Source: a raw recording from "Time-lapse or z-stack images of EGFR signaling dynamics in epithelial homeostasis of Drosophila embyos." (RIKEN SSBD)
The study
The authors film living Drosophila embryos by confocal microscopy, from about stage 10-12 onward, to ask how EGFR-ERK signalling and contact with the vitelline membrane (the covering around the embryo) bear on epithelial integrity. Control and zygotic Egfr[f24] mutant embryos are compared, intact or after laser wounding; other recordings use cultured tissue fragments or an ERK sensor.

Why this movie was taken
It records an Egfr[f24] mutant in lateral view, covering the head and front of the trunk; the collection holds a control filmed in the same view. No wounding is mentioned for this movie. Starting stage was not recorded (about 10-11, inferred). Top panel: Par6-GFP (grey), marking apical epithelial cell junctions. Bottom panel: same field, Par6-GFP green and histone-RFP (chromatin) magenta. Both are maximum projections of 36 planes 0.5 µm apart, so depth is lost; 0.375 µm/pixel. There are 61 frames, one every 5 min, 0 to 300 min; time zero is only the first frame. Four wholly black frames are missing files. The focus range was shifted during recording. Smooth green surface haze is probably vitelline membrane autofluorescence. Images are lightly smoothed with fixed contrast, without bleaching or drift correction.

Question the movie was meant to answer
How do the epithelium's cell junctions, cell arrangement and chromatin behave over time in an embryo mutant for Egfr?

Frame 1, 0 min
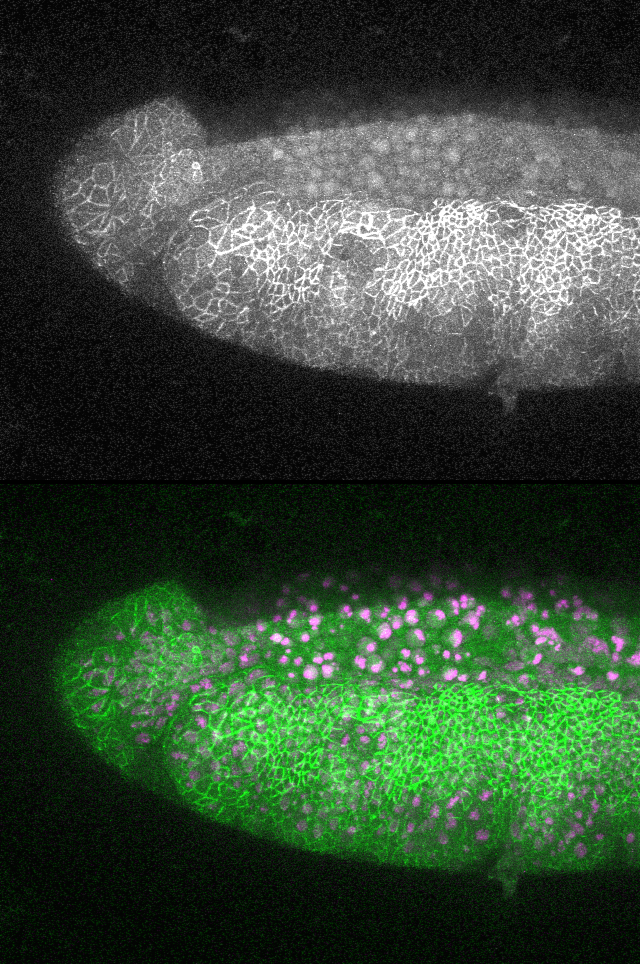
The epidermis of the *Drosophila* embryo is a single-layered epithelium whose cells are sealed at their apical junctions. Par6 belongs to the polarity complex that maintains this apical domain, so Par6-GFP outlines cells that are still polarised and joined, while histone-RFP shows their chromatin. In other work, EGFR signalling patterns the ventral ectoderm and protects amnioserosa cells from apoptosis [PMC5332939], and Egfr mutants lose the amnioserosa early and fail in germband retraction [PMC6945037]. The movie asks whether an epithelium lacking zygotic Egfr stays intact, although maternal product may delay the effects.

The trunk epithelium itself still looks healthy. Its lateral cells keep a dense, continuous Par6 network, and the junction-poor patches in it hold condensed chromatin figures, so they are probably groups of cells rounding up for mitosis. The head cells form a sparser mesh of larger outlines beyond a deep cleft, as in the control. Ventrally, junctions are faint, perhaps partly because the surface curves away.

The defect is dorsal. Where the control carries an amnioserosa with large, intact nuclei, this embryo has rounded bodies with bright, compact chromatin clumps and no junctional outline. They are probably dying amnioserosa cells; macrophages holding corpses or yolk nuclei are alternatives for some.

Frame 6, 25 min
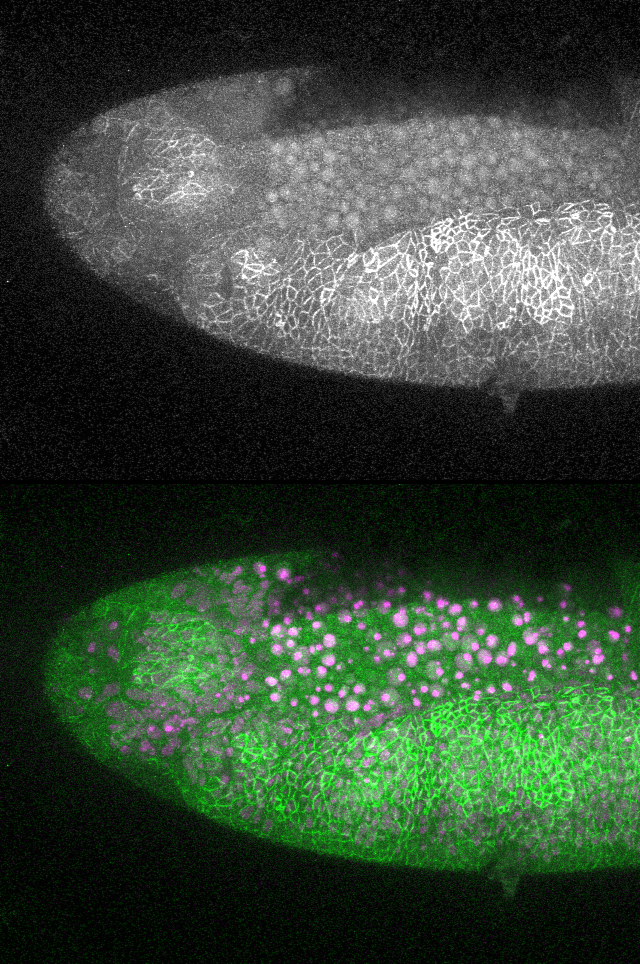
The trunk epithelium holds together through most of its length while its front dorsal margin gives way. Between 10 and 25 min the Par6 border there slopes progressively ventrally, leaving faint nuclei without clear junctions and a small cluster of tightly outlined cells near the head. The nuclei stay in place, so cells are losing apical junctions or sinking below the imaged depth rather than leaving; the focus shift evident in the head by 25 min complicates this, but the change began earlier. The junction-poor patches of the trunk have filled with mesh and their condensed chromatin figures have gone, as expected of cells that rounded up, divided and rejoined the sheet.

Dorsally, irregular chromatin clumps have become smoother spheres of varied sizes. This favours pyknotic, dying cells over yolk nuclei. They persist without obvious clearance or a resolved Par6 network. In the control this region is amnioserosa throughout, so they are most likely its remains.

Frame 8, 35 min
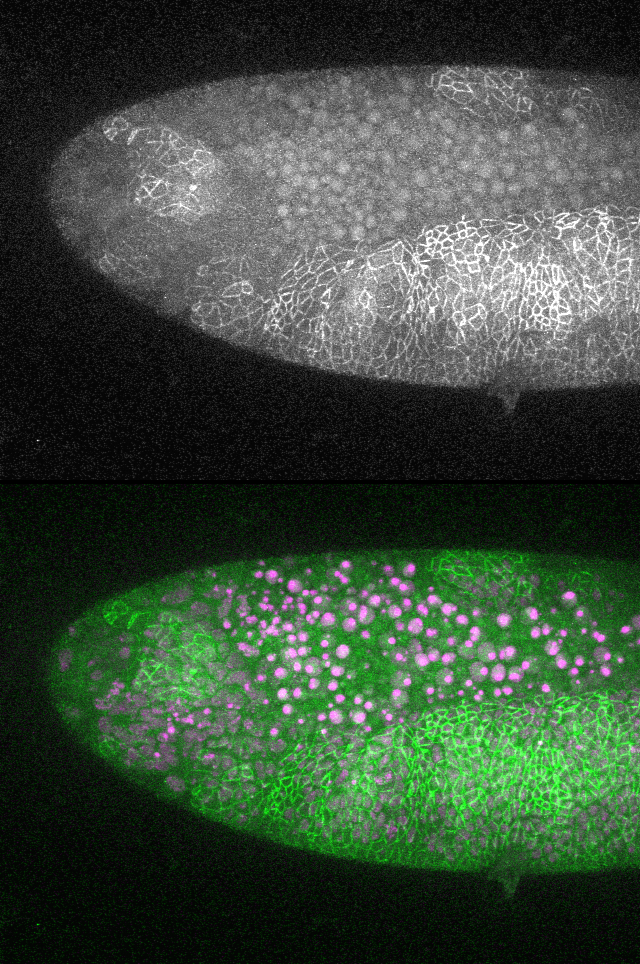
The trunk epithelium keeps its junctions but is losing its junctional link to the head: the tightly outlined cluster at its front has loosened into larger outlines by 30 min. By 35 min a junction-poor strip lies between it and the main sheet, whose front border still slopes ventrally. Pale nuclei fill this strip without a break, so its cells are losing apical junctions or sinking before they disperse. A first cluster of small, compact chromatin bodies appears in the ventral head, an early sign of death there.

A second Par6-positive patch appears at the dorsal edge at 30 min, together with the formerly dark dorsal surface. This abrupt arrival reflects the focus shift, not new epithelium. It carries small, orderly nuclei and is probably the tail end of the extended germband, which lies folded over the dorsal side at this stage.

Between the patch and the trunk, the area that is amnioserosa in the control holds only chromatin spheres. Many are paler bodies with one or more compact masses, and they carry diffuse Par6-GFP without outlines. This favours cells that rounded up, lost their junctions and are dying; macrophages with engulfed corpses remain possible.

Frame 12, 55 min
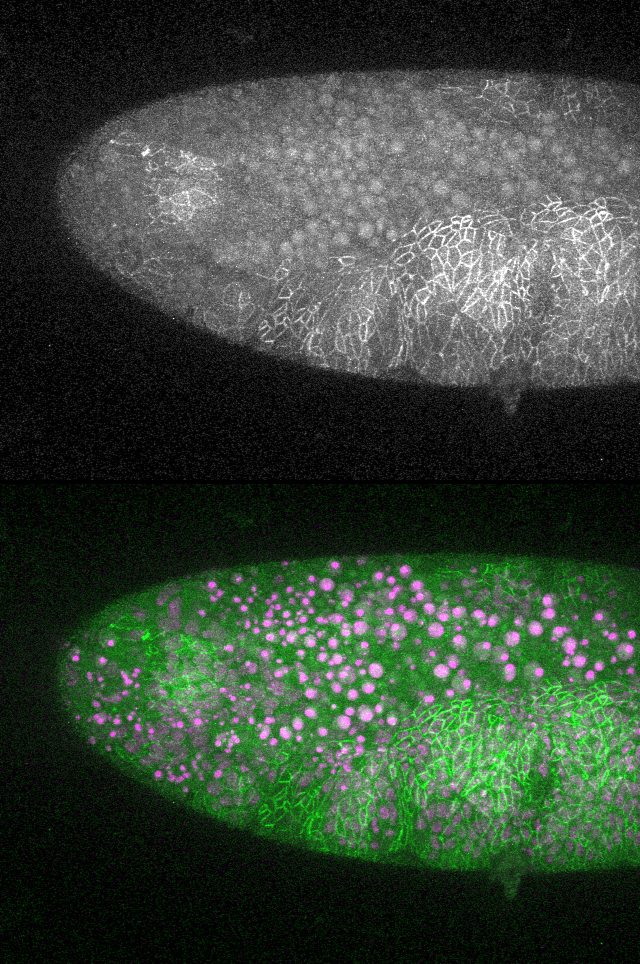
The trunk epithelium is folding into lobes, probably by segmental furrowing. A junction-poor pocket opens within it at about 50 min and by 55 min is a dorsoventral cleft with few nuclei, under a notch in the dorsal margin. Farther forward, narrow, elongated outlines line up in a similar band. The two bands lie roughly 45 µm apart, close to the size of the segmental lobes that the control forms later, which favours folding over tearing. Between these bands the dorsal cells show larger outlines, so they are probably stretching or flattening. Par6 outlines fade ventrally while nuclei stay visible; loss of apical polarity is possible, but so is a changing focal plane, since the dorsal Par6 patch fades too.

Death spreads through the head. Compact chromatin bodies there roughly double by 40 min and triple by 55 min compared with 35 min, first at the tip and ventral side, while nuclei deeper in the head remain closely packed. Small ones then begin to multiply at the trunk's front dorsal margin by 50-55 min, so the change reaches the trunk after the head. Macrophages carrying corpses could account for some of them. The dorsal spheres persist, with no sign of net clearance.

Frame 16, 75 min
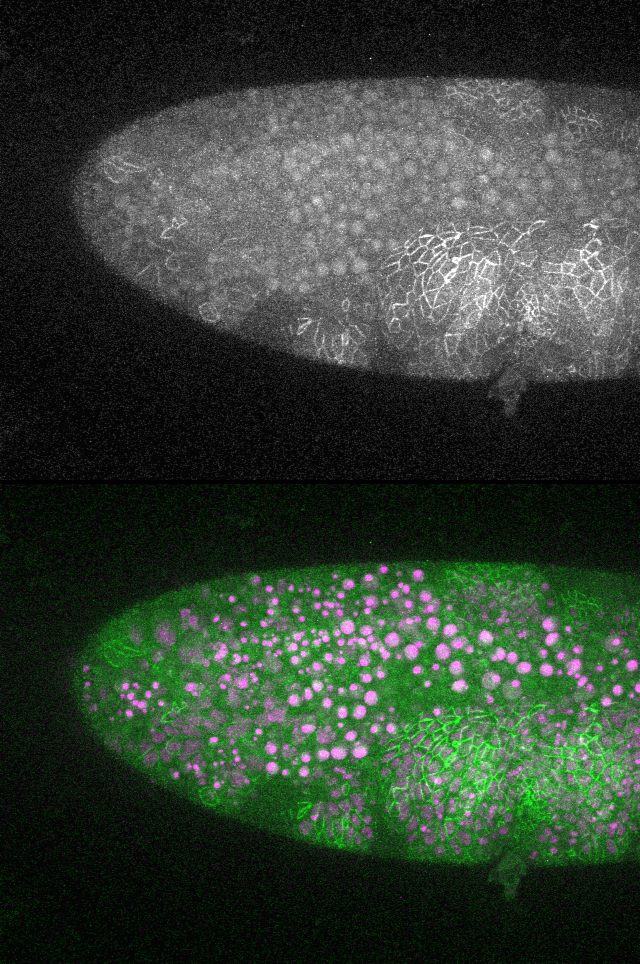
The trunk epithelium divides into lobes while its front end disintegrates. By 60-65 min junction-poor, nucleus-poor gaps flank the front lobe, and this lobe then shrinks to a small cluster with broken Par6 outlines by 75 min, as its cells die, lose apical junctions or sink inward. The gaps have segmental spacing, so they are probably furrows deeper than the imaged stack; only the front lobe is clearly being lost.

The rear cleft widens ventrally, but tiny, tightly packed Par6 outlines gather in it from about 65 min and spread by 75 min. These cells may be constricting apically as the furrow invaginates. The cells between the gaps keep strong junctions, many elongated, and orderly nuclei, so polarity survives locally.

Small compact chromatin bodies become more frequent within the trunk lobes, reaching about 40 by 65 min against 16 at 55 min, suggesting that death is reaching the remaining sheet. In the head, the block of closely packed nuclei shrinks to a small ventral remnant among compact bodies and rounded cells, and the Par6 mesh dwindles to fragments. The head epithelium is therefore losing its cells' arrangement as well as its junctions. The dorsal patch fades and returns, consistent with changing focus.

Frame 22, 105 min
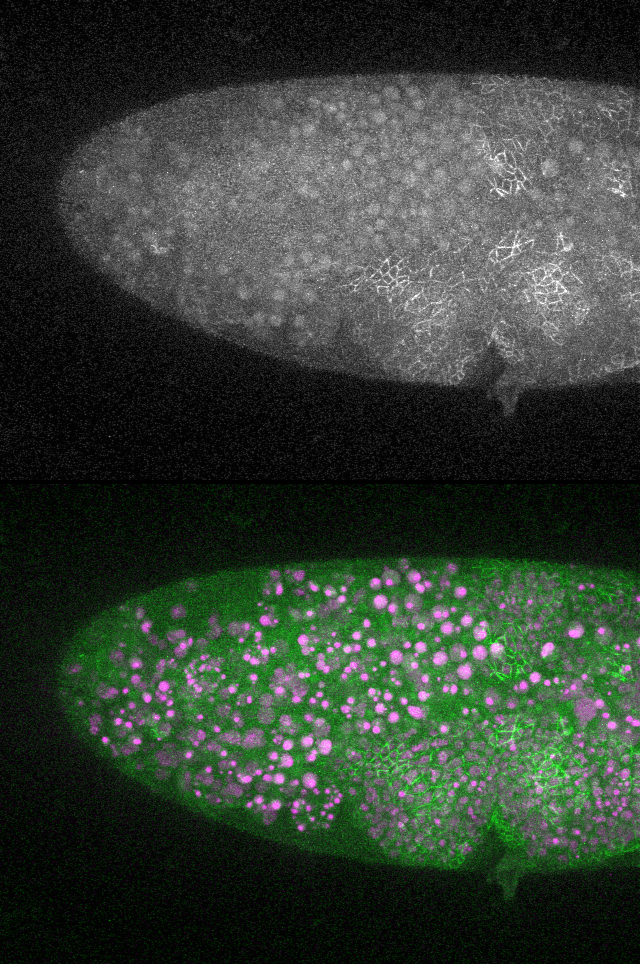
The head epithelium finishes falling apart, while the trunk epithelium loosens its strong Par6 outlines but keeps its cells. By 90-95 min the last closely packed head nuclei have given way to scattered, rounded cells and compact chromatin, and head junctions are down to a few fragments. The front trunk lobe dwindles by 80-90 min, and small, compact chromatin bodies occupy its vicinity from 95 min. Its cells have probably died, although corpses could have moved in. Loss therefore sweeps from the head into the front of the trunk.

In the remaining trunk, the elongated mesh still seen at 80 min is broken by 90 min, and by 95 min only scattered chains and rings of strong junction remain above abundant pale nuclei. Some nuclei form short bright bars, probably metaphase plates, at 80-95 min, and nuclei are smaller and closer together by 105 min, so mitotic rounding probably contributes. A focus change between 90 and 95 min may exaggerate it. By 105 min, finer Par6 outlines resolve over both lobes, even ventrally, so the cells stay polarised and joined. The rear cleft opens as a ventral wedge with a tightly packed, Par6-positive border, consistent with a fold.

The dorsal Par6 patch extends ventrally, and by 105 min bright junction clusters mark its edge and the facing trunk margin. If it is the tail of the germband, the gap between them belongs to the amnioserosa, here replaced by dying bodies; no sealing is due at this stage.

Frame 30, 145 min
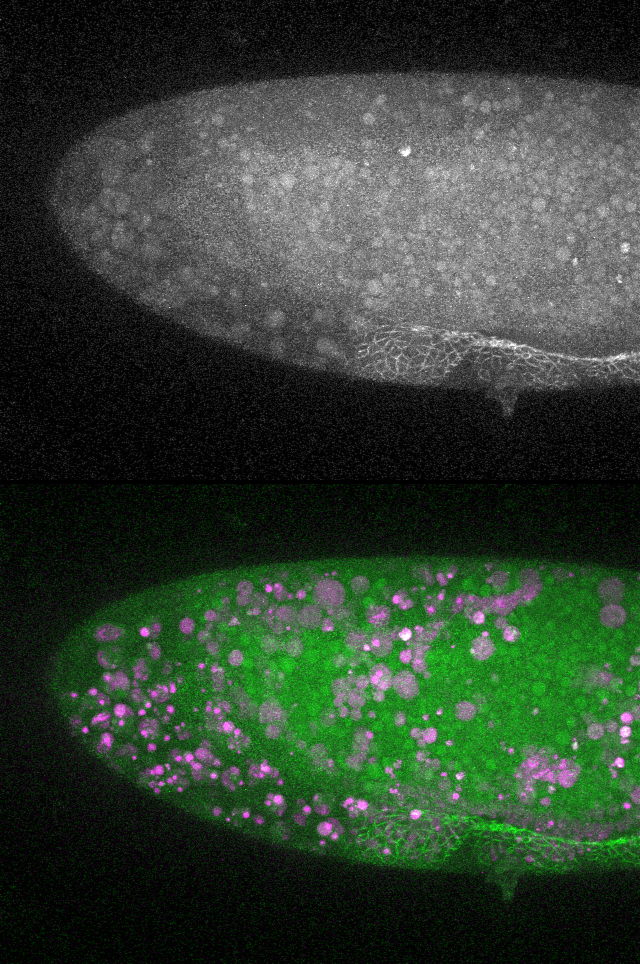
The trunk epithelium draws ventrally, leaving the flank uncovered. Its uneven dorsal border becomes a smooth, Par6-rich rim by 120 min and then moves steadily ventrally at about 1 µm/min, until only a narrow strip remains at 145 min, lowest behind the cleft. Meanwhile the dorsal Par6 patch shifts rearward from about 105 min and leaves view by 120-125 min.

These paired movements resemble germband retraction. In the control, too, the tail of the germband withdraws rearward while the trunk strip, with a similar bright, smooth rim, sinks to the ventral edge at about 0.4 µm/min. A smooth rim is thus not itself a sign of damage. What differs is that the control's gap is spanned by a stretched amnioserosa with large nuclei, whereas here no junctional sheet replaces the retreating one and the rim moves two to three times faster. Without an amnioserosa to resist it, the epidermis probably yields to its own tension, perhaps with contraction along the margin; neither force is reported here.

The rim spans both lobes, so the sheet remains connected. Granular autofluorescence, probably yolk, fills the opening. Compact chromatin bodies thin out there as larger, pale spheres appear. Some are about 11 µm across, similar to pale round nuclei beneath the control's amnioserosa, so they are probably yolk nuclei, although swollen dying cells or laden macrophages would look alike.

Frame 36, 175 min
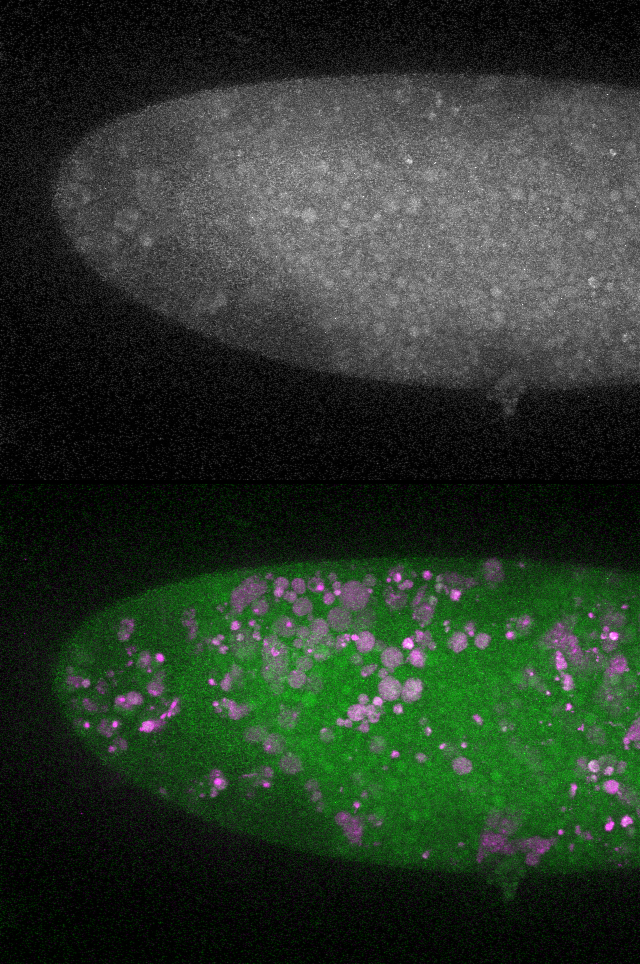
The trunk epithelium finishes retracting and leaves the visible flank without a junctional covering. Its rim thins and slips over the ventral edge, the rear part first by 155 min and the front as a thin Par6 line at 160 min, with nothing left by 165 min. This is displacement out of view, since the mesh was intact when it left; it need not mean the cells died or lost polarity.

Yolk now reaches the ventral margin of the trunk, and chromatin bodies follow the rim. The lobed clump near the rim moves ventrally about 30 µm, a mid-flank sphere about 20 µm, and the dorsal cluster less than 10 µm. That gradient argues against rigid rolling and suggests that the retreating tissue drags the contents beside it. The clumps may be aggregated dying cells, laden macrophages or displaced internal tissue.

Compact bodies in the head thin out and gather into fewer groups, through clearance, sinking or transport.

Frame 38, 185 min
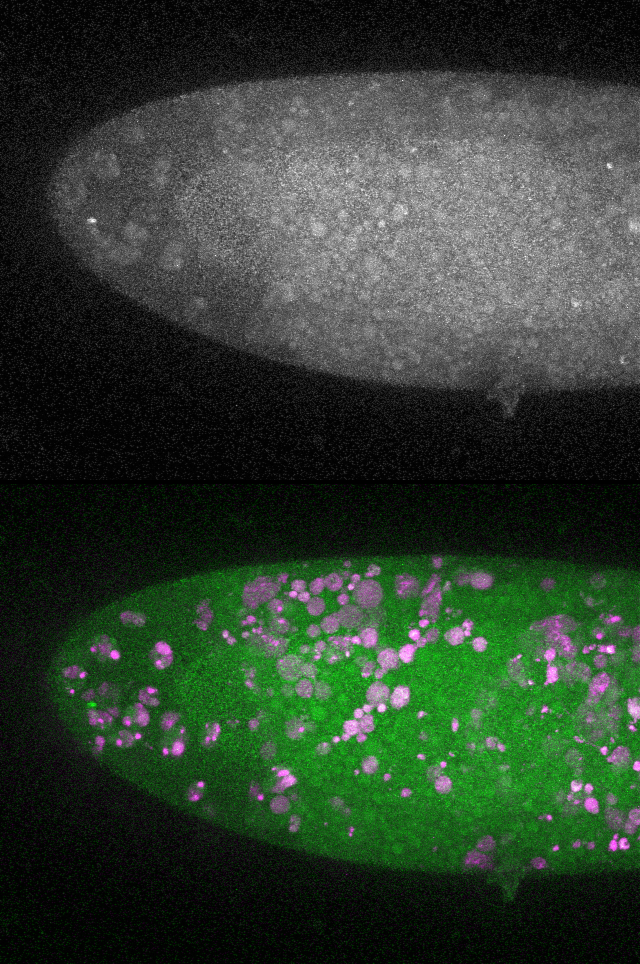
The flank stays without a junctional covering, and its contents keep spreading apart after the epithelium has left view. The rear lobed clump slips a further 5-10 µm ventrally and partly over the edge, while the front one is no longer visible at its former place. A mid-flank chromatin sphere moves about 10 µm, the large pair nearer the dorsal side about 5 µm, and a dorsal rear clump slightly the other way. This continues the earlier gradient, so tissue beyond the visible edge is probably still pulling, or yolk is flowing in its wake.

In the head, scattered chromatin now forms rounded units about 10 µm across, each pairing paler material with one or more compact pieces. Matching round bodies appear faintly in the Par6 channel. This strengthens the reading of macrophages packed with corpses, although clustered apoptotic fragments are possible and uptake itself is not visible. Overall chromatin debris remains abundant, showing no clear net clearance.

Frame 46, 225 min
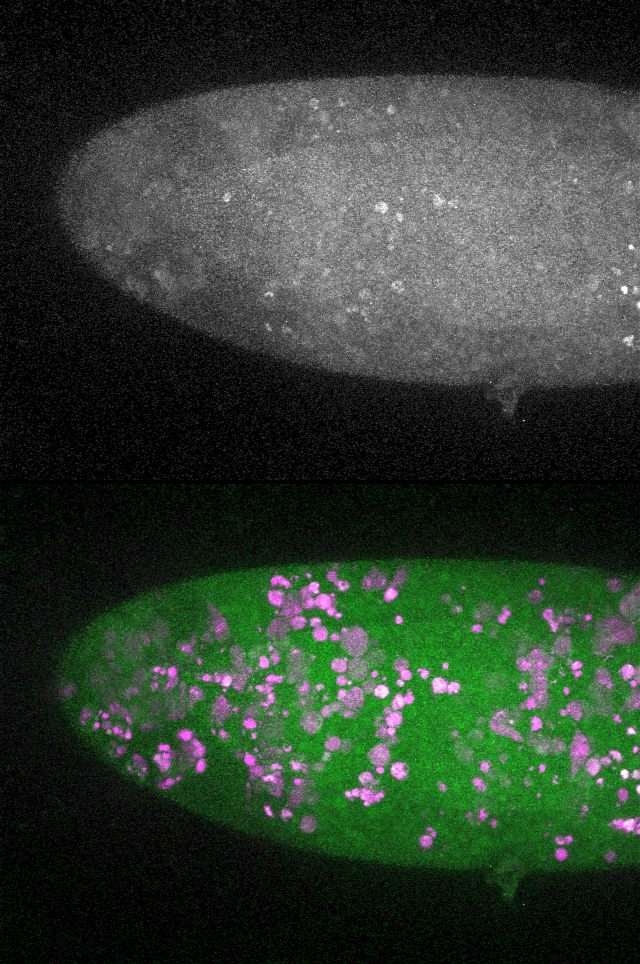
Dead-cell material now packs the boundary between head and trunk, perhaps carried partly by living macrophages. That zone was sparse at 185 min; clusters line its ventral and then dorsal sides by 190-200 min, and by 220-225 min small, compact chromatin pieces fill it. Groups here rearrange within 5-10 min, some briefly drawn out, while neighbouring trunk spheres keep their arrangement. Motile, corpse-laden cells would do this, and in other work macrophages stay highly motile while carrying corpses [PMC7612538], but local flow of the yolk or new death there fits as well. Closely packed pale nuclei appearing in the head from 205 min may be deeper tissue, as yolk granules blur and focus probably changed.

In the trunk, spheres drift steadily ventrally: about 17 µm near the dorsal side, 25-28 µm at mid-flank and about 21 µm nearer the ventral side. The movement is no longer strongest beside the vanished rim but at mid-flank, so bulk flow or rolling of the contents now seems likelier than local pulling alone.

No Par6 mesh returns. A few chromatin bodies become bright in the Par6 channel from about 200 min, perhaps condensed dying cells or autofluorescence, without rebuilding junctions.

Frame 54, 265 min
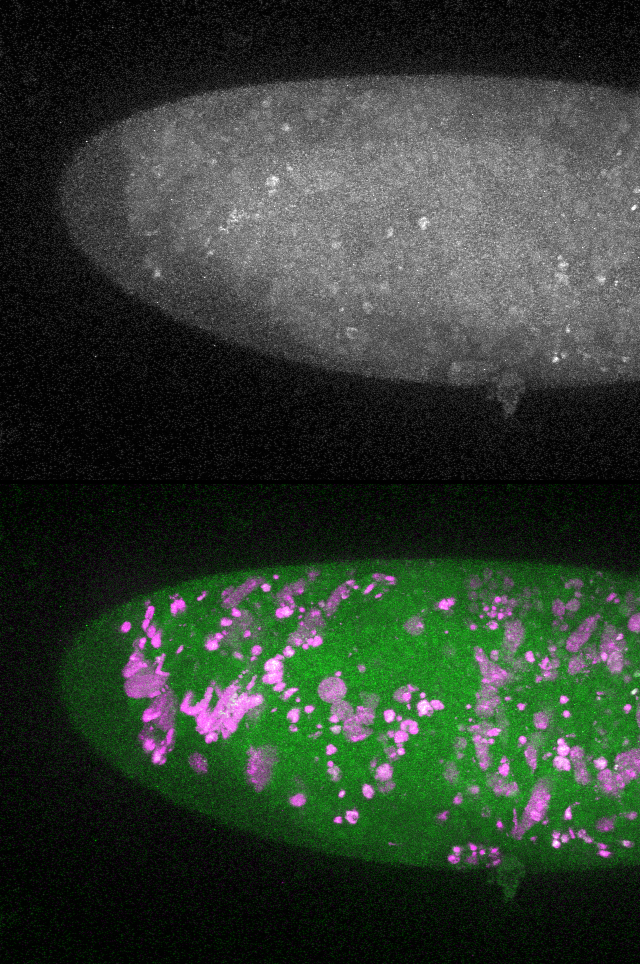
The head tissue withdraws behind the visible surface, and the yolk-filled contents then surge into the space it leaves. The pale head nuclei fade by about 250 min, and by 260 min only a few chromatin clusters lie ahead of the main mass. By 265 min the yolk front lies roughly 10-20 µm farther forward and the leading chromatin about 25 µm, while a large mid-flank sphere advances only about 3 µm. The new comb-like chromatin is probably clumps moving while the stack was acquired, not stretched nuclei, so the flow was fast. A pressure change or contraction of hidden tissue could drive it; the egg outline stays still.

A lobed cluster on the ventral side moves rearward about 60 µm from 240 to 265 min, opposite to the surge, while the mid-flank sphere drifts ventrally and forward. It moves only about 1 µm/min at first, then about 5 µm/min, spreading out as it goes, in the very interval when the yolk surges. A corpse-laden macrophage is possible, but this timing fits counterflow along the ventral side at least as well.

No Par6 mesh returns.

